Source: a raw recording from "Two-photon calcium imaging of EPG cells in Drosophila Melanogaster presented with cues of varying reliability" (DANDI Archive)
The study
The authors image EPG neurons, the head-direction (compass) cells of the Drosophila central complex, while flies get cues of varying reliability, to ask how reliability shapes the head-direction signal and how cues are combined and learned.

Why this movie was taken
It is one of many recordings, not chosen for its content. A head-fixed adult female (fly 63, 60D05/GCaMP7f) walks on a ball while a bright stripe rotates in open loop, independent of her turns; its speed, direction and position are not in the file. GCaMP7f brightens with calcium. The protocerebral bridge runs across the frame; each half maps the full circle of directions. Top: fluorescence, mean of 12 planes, so depth is lost. Bottom: rise above each pixel's 20th percentile in this clip, more smoothed; leftover brain movement also shows there. Clip 0 to 29.88 s, 138 frames about 0.22 s apart, each averaging two volumes; motion-corrected in plane, fixed contrast. Scale not recorded; view rotated, possibly mirrored. Ball heading (to 27 s): turning to about -115 degrees by 4 s, nearly constant until about 17 s, then turning again, to -345 at 25 s and -277 at 27 s.

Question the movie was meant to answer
Where in the bridge is EPG activity, and does it change over time with the rotating stripe or the fly's own turning?

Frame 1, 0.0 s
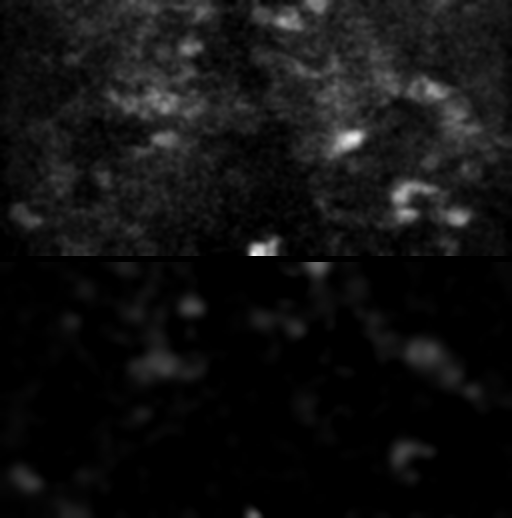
The EPG neurons form the fly's compass, and at the start they appear only weakly active, with one faint patch of raised calcium in each half of the protocerebral bridge. Each EPG cell receives input in one wedge of the ellipsoid body, a ring-shaped neuropil, and sends an axon to one bridge glomerulus. From other work, local excitation and broad inhibition confine activity to one bump on the ring, which the axons copy into both bridge halves [PMC9477501]. Turning signals push the bump around the ring, while visual ring neurons, through plastic inhibitory synapses, tie it to landmarks [PMC12724720]. Here the stripe rotates regardless of the fly's turns, so the two inputs can disagree; the test is which one the bump follows, if either.

GCaMP7f is raised in an outer stretch of the arching half-bridge and in a broader, weaker patch across the midline that lies closer to it. That asymmetry fits two copies of one heading, since the halves repeat the map in the same direction rather than as mirror images, but a single frame cannot prove it. The compact bright spots away from the arc, including a hooked one, are probably cell bodies or neurites; several barely rise above their own baseline, so brightness alone does not mean activity.

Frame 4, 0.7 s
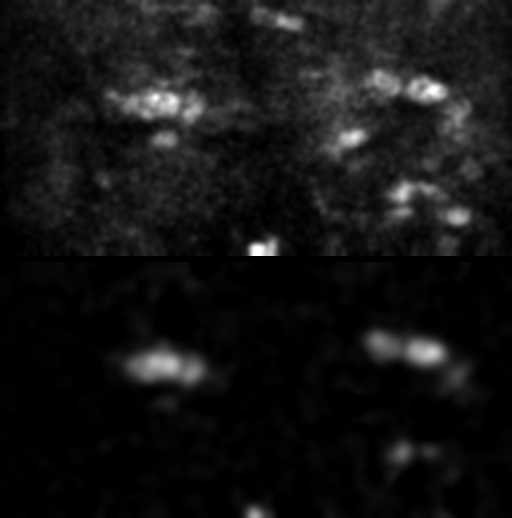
The EPG bump is strengthening in place, with calcium rising in both bridge halves together. From 0.2 to 0.7 s GCaMP7f climbs steadily in the same patches, which now resolve into adjoining lumps, probably single glomeruli, while the rest of the bridge stays dark. Recurrent excitation sharpened by broad inhibition would produce this, and the paired rise fits one bump read out twice. In other work the bump grows when flies turn fast [PMC12724720], but her heading changes by only about 3 degrees in the first second, so turning is an unlikely cause here. The stripe, forward walking or arousal could drive it instead; none of these is recorded.

The first step is less trustworthy: several compact spots vanish within 0.2 s as the lumps sharpen, which suggests the brain moved in depth. The active stretch I called outer also includes a glomerulus nearer the midline, so that appearance is not proof of bump movement. No clear shift follows, as expected when she has barely turned.

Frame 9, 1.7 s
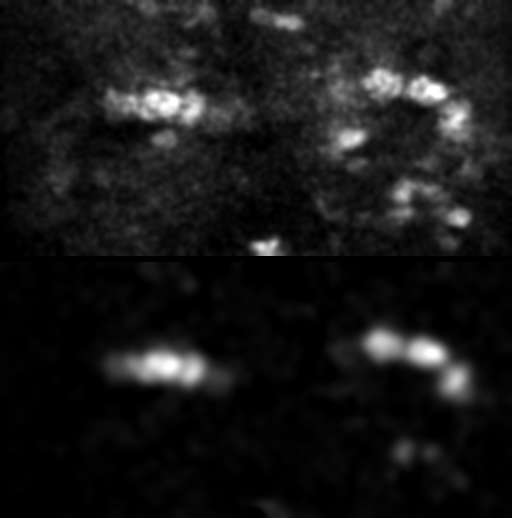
The EPG bump is still strengthening and is now widening as neighbouring glomeruli join. In the strongly arching half, GCaMP7f rises first in the glomerulus nearer the midline, by 1.1 s. It then climbs more steeply in the outermost of the three, which was faint at 0.7 s and nearly matches the others by 1.7 s. Across the midline the core brightens and weaker activity appears on both flanks. Because the original peaks do not fade, this is growth and spread more than a clean shift.

Stronger drive probably lets local excitation recruit cells at the bump's edges despite broad inhibition. The late outer rise could also be the leading edge of a rotation, with slow calcium decay keeping the older glomeruli bright, but the two-sided spread across the midline argues against a simple one-way move. Neither her turning nor the stripe can be singled out as the cause. The hooked structure barely changes, so this is not a general brightening.

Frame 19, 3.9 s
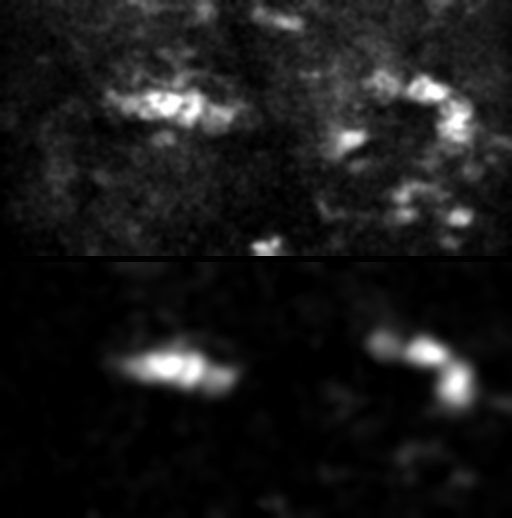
The EPG bump is now rotating, by roughly half a glomerulus, rather than just growing. It holds until about 2.4 s. Then, in the strongly arching half, GCaMP7f drops steadily in the glomerulus nearest the midline, to about half its peak by 3.9 s, while the outermost one brightens and the middle one stays strong. Across the midline the outer flank fades and the flank nearer the midline roughly doubles. One copy thus moves outward and the other inward, as expected if both halves repeat the map in the same direction.

Asymmetric drive probably excites cells ahead of the bump while inhibition silences those behind, with calcium decay smoothing the handover. The late outer rise at 1.7 s may therefore have been the leading edge after all. Her turn could supply this drive, but she turns about 80 degrees in this interval while the bump shifts only 20 to 25, far short of a full-gain response; the stripe may oppose it or contribute, and its motion is unknown.

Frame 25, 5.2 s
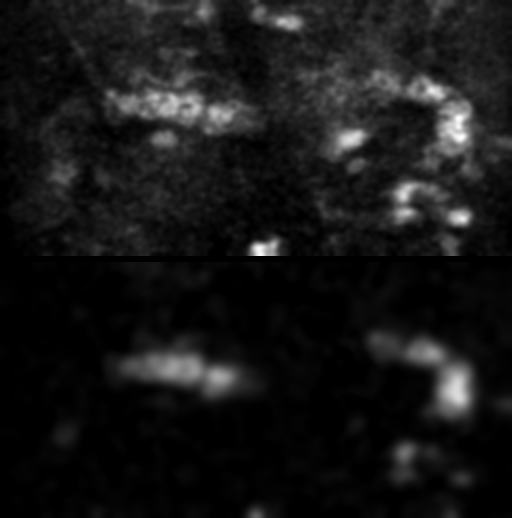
The EPG bump is weakening while still edging in the same direction. Across the midline, the core's GCaMP7f falls steadily from 4.1 s, while the flank nearer the midline rises modestly and matches or slightly exceeds it by 5.2 s, with a faint extension beyond. In the strongly arching half, the middle glomerulus dims and the outermost stays strongest, its signal reaching slightly farther outward.

The fading fits her turn ending near 4 s, since movement-related drive probably lapses and less excitation sustains the bump. Slow calcium decay can explain the dimming of the trailing cells, but not the rise ahead of them, so some input is probably still pushing the bump. With her heading nearly constant, the rotating stripe becomes a stronger candidate, though a delayed turning response or internal drift remains possible. The hooked structure brightens as the bump fades, perhaps from a small depth shift or its own calcium, so part of the dimming could be motion.

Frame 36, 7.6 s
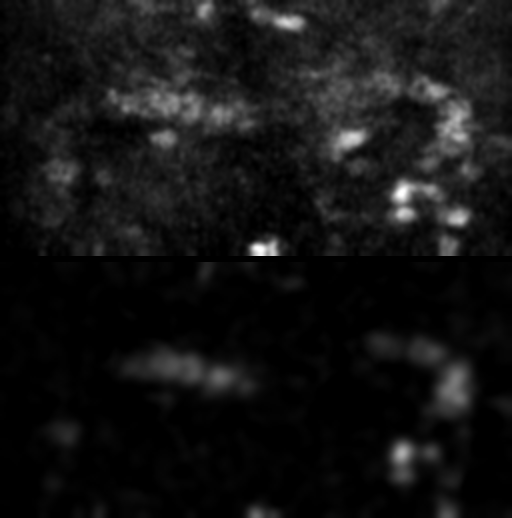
The EPG bump is now fading almost in place: its rotation has stalled while its amplitude falls in both bridge halves. In the strongly arching half, the outermost glomerulus stays strong until about 6.1 s and then dims. The glomerulus nearest the midline recovers slightly up to 6.8 s before fading too. Across the midline, the core and inner flank decline together without a sustained handover.

This weakens my suggestion at 5.2 s that input was still pushing the bump forward. With her heading nearly constant, turning drive has probably lapsed, leaving recurrent excitation to hold a weaker bump where it stopped. The decline lasts over a second, so it probably reflects less firing rather than GCaMP7f decay alone. If the stripe is moving appreciably, the bump is not visibly following it here.

The hooked structure and a few other off-bridge spots brighten late as the bridge dims, so a depth shift may exaggerate the fade.

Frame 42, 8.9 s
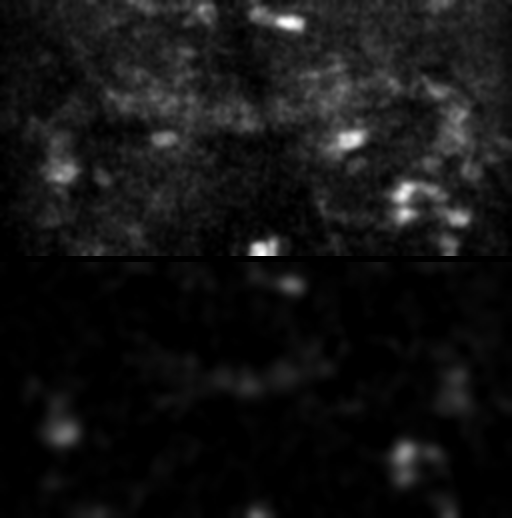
The EPG bump is collapsing at its old place, and the weak activity left behind is shifting around the ring, by roughly two glomeruli. GCaMP7f falls steadily in both half-bridges until about 8.5 s. Across the midline, the old core nearly disappears, while faint signal persists in its innermost part and by 8.7 to 8.9 s extends over the midline into the inner end of the arching half. That half otherwise keeps only a dim outermost patch. At the far outer end of the opposite half, a patch rises steadily as the rest falls, more than doubling to become the strongest signal along the bridge by 8.9 s.

Because each half maps the full circle, its two ends represent neighbouring directions, so activity at both ends is probably one bump wrapping around in the same direction as before. With her heading nearly constant, the stripe or internal drift could cause this, whereas absent turning drive probably explains the collapse.

The signal is still weak. The far outer patch could be a cell body, but it sits where the bridge ends and rises with the inner end of the other half. An off-bridge spot brightens too, so a depth shift may contribute.

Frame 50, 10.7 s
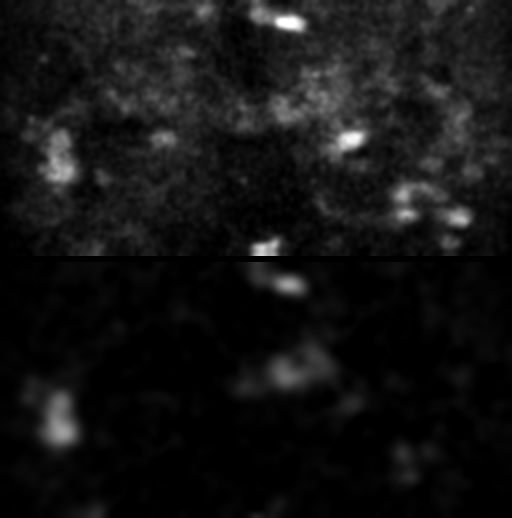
The EPG bump is re-forming around the ring from where it faded. In the arching half, residual GCaMP7f in the outer glomeruli is nearly gone by 9.8 s, while the inner end brightens gradually and spreads outward through 10.7 s. In the opposite half, the far outer patch strengthens and extends inward along the bridge. Only weak signal remains at that half's inner end.

Since opposite ends of each half represent neighbouring directions, this paired appearance supports the wraparound suggested at 8.9 s, in the same rotational direction as before. The far outer patch is therefore more likely a glomerulus than a cell body.

Her heading is nearly constant, so the rotating stripe is a good candidate: visual ring neurons could be releasing a new wedge from inhibition, which recurrent excitation then builds into a bump. Internal drift remains possible. The bump recovers without a turn, but only to about a third of its strength while she was turning, so movement probably still sets much of its gain. The hooked structure fades, so a depth shift may contribute, but it would not readily explain this paired handover.

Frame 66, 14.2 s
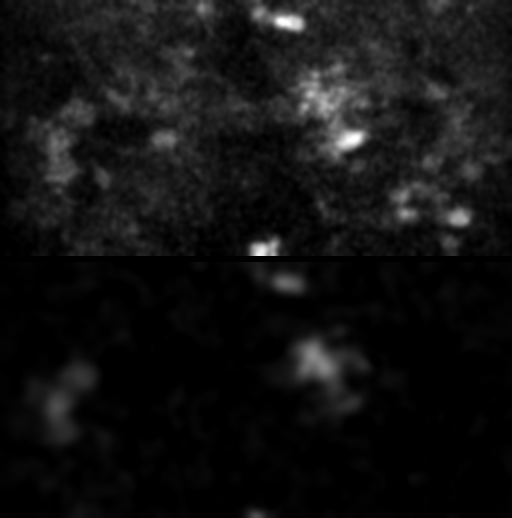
The re-formed EPG bump is rotating onward in the same direction, by roughly one glomerulus, although her heading is nearly constant. Both copies peak near 11.0 to 11.3 s, at only about a third of the bump's strength while she was turning, and dim until about 12.4 s, as residual GCaMP7f around the midline disappears. In the arching half, activity then rebuilds farther outward from the inner end. In the opposite half, the far outer patch keeps fading while its neighbour toward the midline emerges by about 13.4 s and strengthens. This handover makes a glomerulus the better reading of that outer patch.

Without an ongoing turn, a visual push from the rotating stripe is the leading explanation: ring neurons probably inhibit the old wedge and spare the next, where recurrent excitation rebuilds the bump. Internal drift remains possible because the stripe's motion is unknown. The mid-interval dip could reflect mismatch between a moving cue and absent turning signals. The hooked structure dims too, so depth may affect amplitude, but not readily this coordinated shift.

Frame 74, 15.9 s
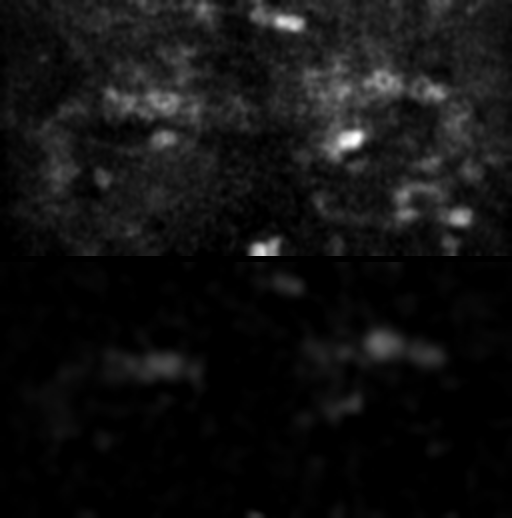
The EPG bump first holds its place, then jumps roughly two to three glomeruli in the same rotational direction. Until about 15.0 s both copies stay put, though in the arching half the flank farther outward doubles before the core begins to dim at 15.3 s. By 15.7 s GCaMP7f is weak over both old and new positions. At 15.9 s the arching half is strongest farther outward, while the opposite half has exchanged its far outer patch for glomeruli nearer the midline.

Recurrent excitation probably pins the bump until input favouring a new wedge wins, whereupon broad inhibition suppresses the old one. That would give a hold and a quick handover, with a trough between, rather than smooth rotation. With her heading nearly constant, the stripe remains the leading candidate, but a spontaneous jump is possible. The hooked structure hardly changes, so a depth shift cannot easily explain the paired move, though it might affect the sharper glomerular outlines.

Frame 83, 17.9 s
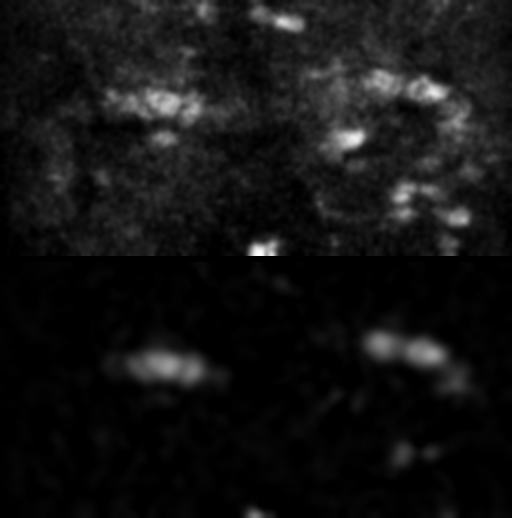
The EPG bump is growing stronger and still leaning in the same rotational direction, now as her turning resumes. In the arching half, the glomerulus farther outward draws level with its neighbour by 16.6 s. Both then brighten from about 17.0 s, and a third, still farther out, joins by 17.4 s. Across the midline, the core and the flank nearer the midline strengthen together. Because the trailing glomeruli stay bright, this is growth with a forward bias of less than one glomerulus, not another jump.

Renewed turning drive probably adds excitation that recurrent connections amplify, and this turn has the same sign as the first, which moved the bump the same way. The bias began slightly before the turn, however, so the stripe may also contribute; agreement between the two could explain the growth. The bump appears to be back near its starting glomeruli, although her heading differs, so its offset from heading has changed.

The hooked structure brightens, so a small depth shift might affect amplitude. A compact spot just off the bridge near the midline dims instead; it brightened while the bump lay at the arching half's inner end, so it is probably a cell body or neurite of those EPG cells, now falling silent.

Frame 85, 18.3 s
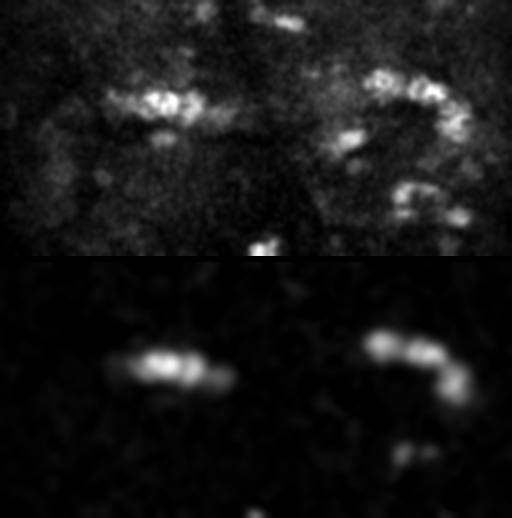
The EPG bump is surging: its calcium nearly doubles within 0.4 s while it stays almost in place and widens at its leading edge. In the arching half, GCaMP7f in the outermost glomerulus jumps from faint to strong, mostly by 18.1 s, and matches its two neighbours by 18.3 s; those two also brighten. Across the midline, the core gains by more than half and a further glomerulus toward the midline joins, while the outer flank strengthens slightly.

The new recruitment is outward in one half and inward in the other, as one bump read out twice should give, but because the trailing cells rise too, the bump's centre moves only a fraction of a glomerulus. Resumed turning is a strong candidate for the added drive: in other work the EPG bump grows when flies turn fast [PMC12724720], and turning signals probably excite cells just ahead of the bump, with recurrent excitation amplifying all of them. The stripe could be pushing the same way.

The hooked structure hardly changes, so a depth shift is an unlikely cause.

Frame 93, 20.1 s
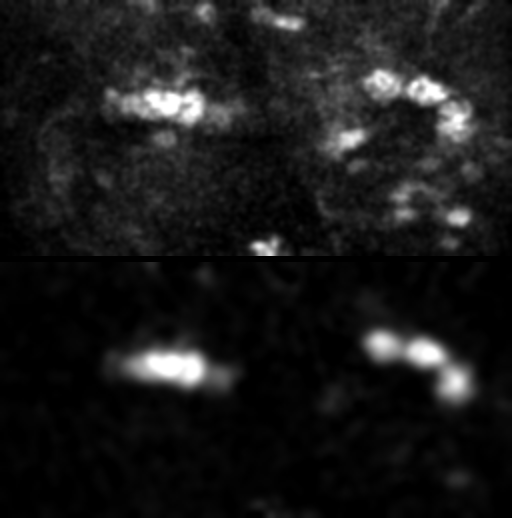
The EPG bump has stopped advancing and is holding a broad, strong position. In the arching half, the same three glomeruli stay active throughout, with the middle one brightest by 20.1 s. Across the midline, the core's GCaMP7f gains modestly and activity on its outer flank persists and strengthens slightly. The faint inner extension rises until about 19.2 s, then slips back, so no handover follows.

Because the trailing glomeruli stay bright for nearly two more seconds, they are probably still firing, not just showing slow calcium decay.

Turning drive probably raises excitation across the bump, while recurrent connections hold it in place. She turns about 65 degrees here, roughly one and a half glomeruli's worth, so the hold could mean that the stripe opposes or anchors the bump, or that integration gain is low. The hooked structure fades, so a depth shift may contribute to the small brightening.

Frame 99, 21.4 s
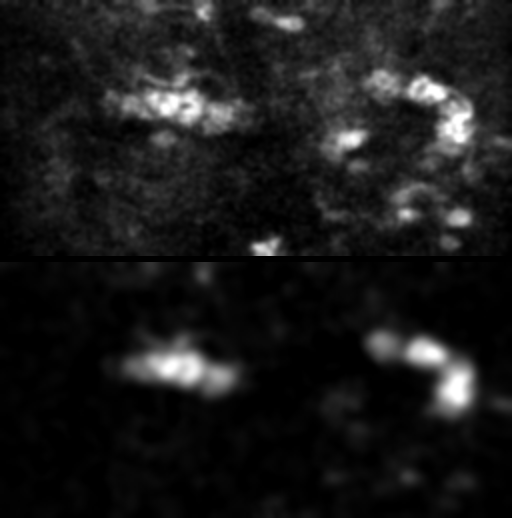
The EPG bump is rotating again, by about a third of a glomerulus in the same direction, and this time cells hand over activity rather than just joining. In the arching half, GCaMP7f falls in the glomerulus nearest the midline, mostly by 20.7 s, while the outermost one brightens and extends outward until about 20.9 s; the middle one stays strong. Across the midline, the outer flank and core dim as the inner flank strengthens. Little changes after 20.9 s.

Her turning is a good candidate. In other work, PEN neurons combine heading with turning and feed back to a neighbouring part of the ring [PMC5440168], exciting the leading edge while broad inhibition quiets the trailing one. Yet she turns about 75 to 80 degrees here, her fastest stretch, while the bump shifts only about 15, so the stripe or the attractor itself probably holds it back. Unlike the jump at 15.9 s, no trough appears, so turning drive probably sustained the bump through the handover. A fine process emerging beside the core hints at a small depth shift, which would not readily explain matched changes in both halves.

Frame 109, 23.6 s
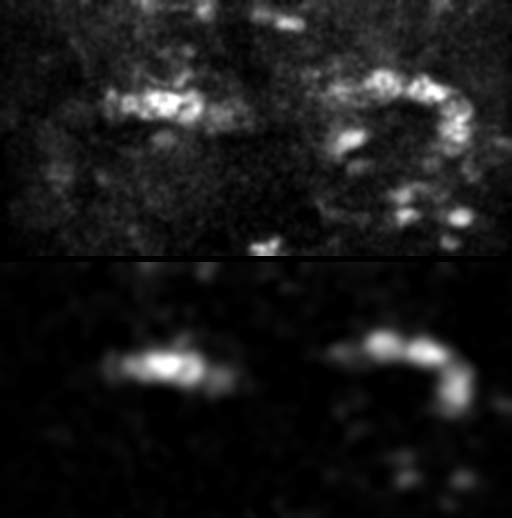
The EPG bump is reversing, sliding back by about half a glomerulus, its first clear move against the earlier direction. It holds until about 22.0 s. Then, in the arching half, GCaMP7f rises in the glomerulus nearest the midline, mostly by 22.5 s, and the outermost one dims progressively. By 23.6 s faint activity reaches still farther toward the midline. In the opposite half, the inner flank fades while weak activity extends outward, so both copies retreat together.

Her heading keeps advancing by about 30 degrees over this interval in the direction of her earlier turns, so turning drive alone cannot explain a retreat. One possibility is that turning had pushed the bump ahead of the wedge favoured by the stripe, and visual inhibition is now pulling it back; a change in stripe direction or drift would also fit. The middle glomerulus stays strong, so the bump slides without collapsing. The hooked structure changes shape, hinting at a small depth shift, but matched opposite changes in the halves favour real movement.

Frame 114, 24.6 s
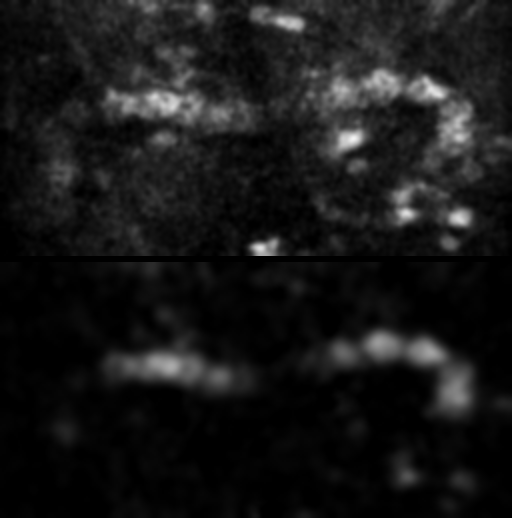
The EPG bump is flattening: its peak weakens while its edges hold or fill in. Across the midline, the core's GCaMP7f falls steadily, most clearly after 24.0 s, to well under its level at 23.6 s; the inner flank barely changes, so it stands out more, and faint signal grows beside the midline and at the half's far outer end. In the arching half, the three main glomeruli dim and a fourth, nearer the midline, strengthens gradually, with faint signal beyond it by 24.6 s.

That fourth glomerulus continues the backward slide in the arching half, but the other copy shows no matching shift, so this is broadening more than a coherent rotation. The clean visual pull-back I proposed at 23.6 s is therefore less convincing.

Weaker excitation at the core probably lowers the broad inhibition it recruits, letting flanking cells become active. Her turning has slowed to about 10 degrees per second, so fading movement drive could explain the weaker core, and disagreement between turning and stripe inputs could spread the rest. A small depth shift may blur glomeruli, but would not readily explain this gradual redistribution.

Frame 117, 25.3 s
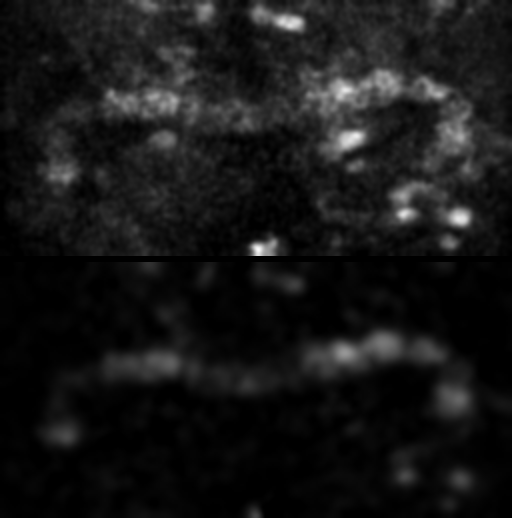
The EPG bump is dispersing into weak activity around much of the ring, with its weight leaning backward, against its earlier rotation. Across the midline, GCaMP7f in the core falls steadily and the inner flank fades into a faint band reaching the midline, while the far outer patch gradually strengthens. In the arching half, the outer glomeruli dim as the fourth brightens and a fifth joins nearer the midline.

The far outer patch and the inner end of the arching half were paired when the bump re-formed at 10.7 s, so their joint rise supports backward recruitment. The inner flank across the midline, which held up at 24.6 s, is now fading with the core.

Her heading backs up between 25 and 27 s, so reversed turning drive may now contribute, though the lean began earlier and the stripe could be pulling too. Conflicting inputs probably leave no wedge strong enough to suppress the rest. An off-bridge spot near the midline brightens again as it did when the bump last lay here, so it probably belongs to the recruited cells rather than marking a depth shift.

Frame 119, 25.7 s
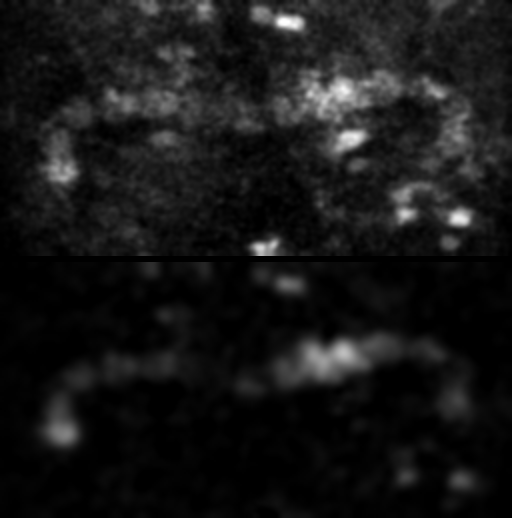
The EPG bump is re-forming at a new position, roughly three to four glomeruli back from where it sat before it dispersed, close to half the ring. In the arching half, the fourth and fifth glomeruli strengthen through 25.5 s and dominate by 25.7 s, while the outer ones fade. In the opposite half, the far outer patch doubles and extends along its neighbour as the old core and the faint band near the midline dim.

The dispersal I described at 25.3 s now looks like the trough of a handover, as at 15.9 s but in the opposite direction. The direction is clearest in the arching half, where activity steps back glomerulus by glomerulus; in the opposite half the new patch rises mainly at a distance while the old core fades. Once the new wedge gains the advantage, recurrent excitation probably amplifies it and broad inhibition silences the old one; slow calcium decay may hide how abruptly firing switches.

Her reversing turn matches this direction, but she turns back only about 15 degrees here, so the stripe or attractor dynamics probably do most of it. The hooked structure hardly changes, making a depth shift an unlikely explanation.

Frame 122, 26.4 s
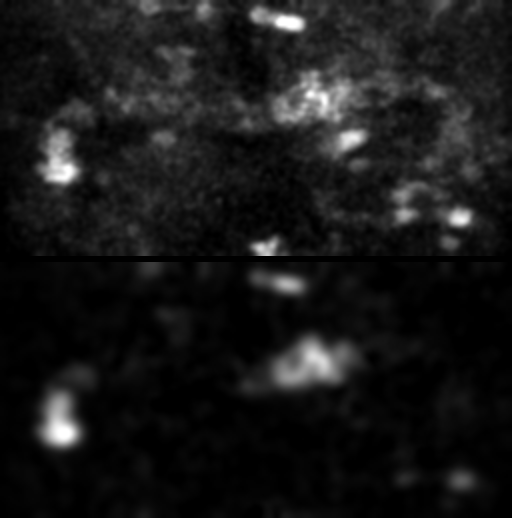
The EPG network is settling on the backward position: the new bump sharpens as the remaining activity elsewhere on the ring is silenced. In the opposite half, GCaMP7f climbs steadily in the far outer patch and its neighbour, while the old core dims by 26.0 s and is nearly gone by 26.4 s. In the arching half, the outer glomeruli fade over the same time, and the bump narrows and edges toward the midline by perhaps half a glomerulus.

This completes the handover begun at 25.3 s. The winning cells probably recruit enough broad inhibition to stop firing elsewhere, and the loss of old signal over about half a second is compatible with GCaMP7f decay after firing has ceased. Her slow reverse turn and the stripe could both favour this wedge.

The copy in the opposite half brightens more than its partner, perhaps from uneven sampling of the two halves. The hooked structure dims slightly, but a depth shift would not easily produce growth and loss along the same half-bridge.

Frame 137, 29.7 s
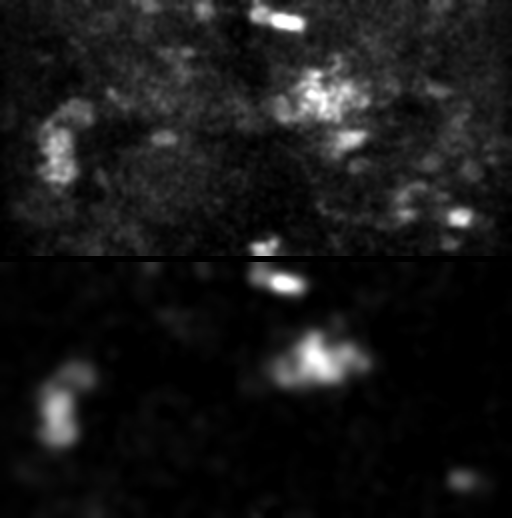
The EPG bump holds its new position for about two and a half seconds, then starts rotating forward again, by roughly a third of a glomerulus. Both copies stay in place through about 28.8 s. In the opposite half, GCaMP7f then declines in the far outer patch, slightly by 29.0 s and to little more than half by 29.7 s, while its neighbour toward the midline stays active and the next one along the bend brightens. In the arching half, the faint extension at the midline fades, the inner flank dims, and the core and outer flank strengthen by 29.7 s.

The hold suggests that recurrent excitation and broad inhibition had stabilised the new bump. The smooth handover, without a trough, implies a modest push that kept the bump intact. The stripe, a renewed turn or drift could supply it, since her heading is not given after 27 s.

The compact off-bridge spot near the midline, which also brightened when the bump lay here from 9 to 15 s, keeps rising until about 27.0 s while the bridge barely changes. It is probably a cell body of this wedge, where calcium would build more slowly than in the axons.

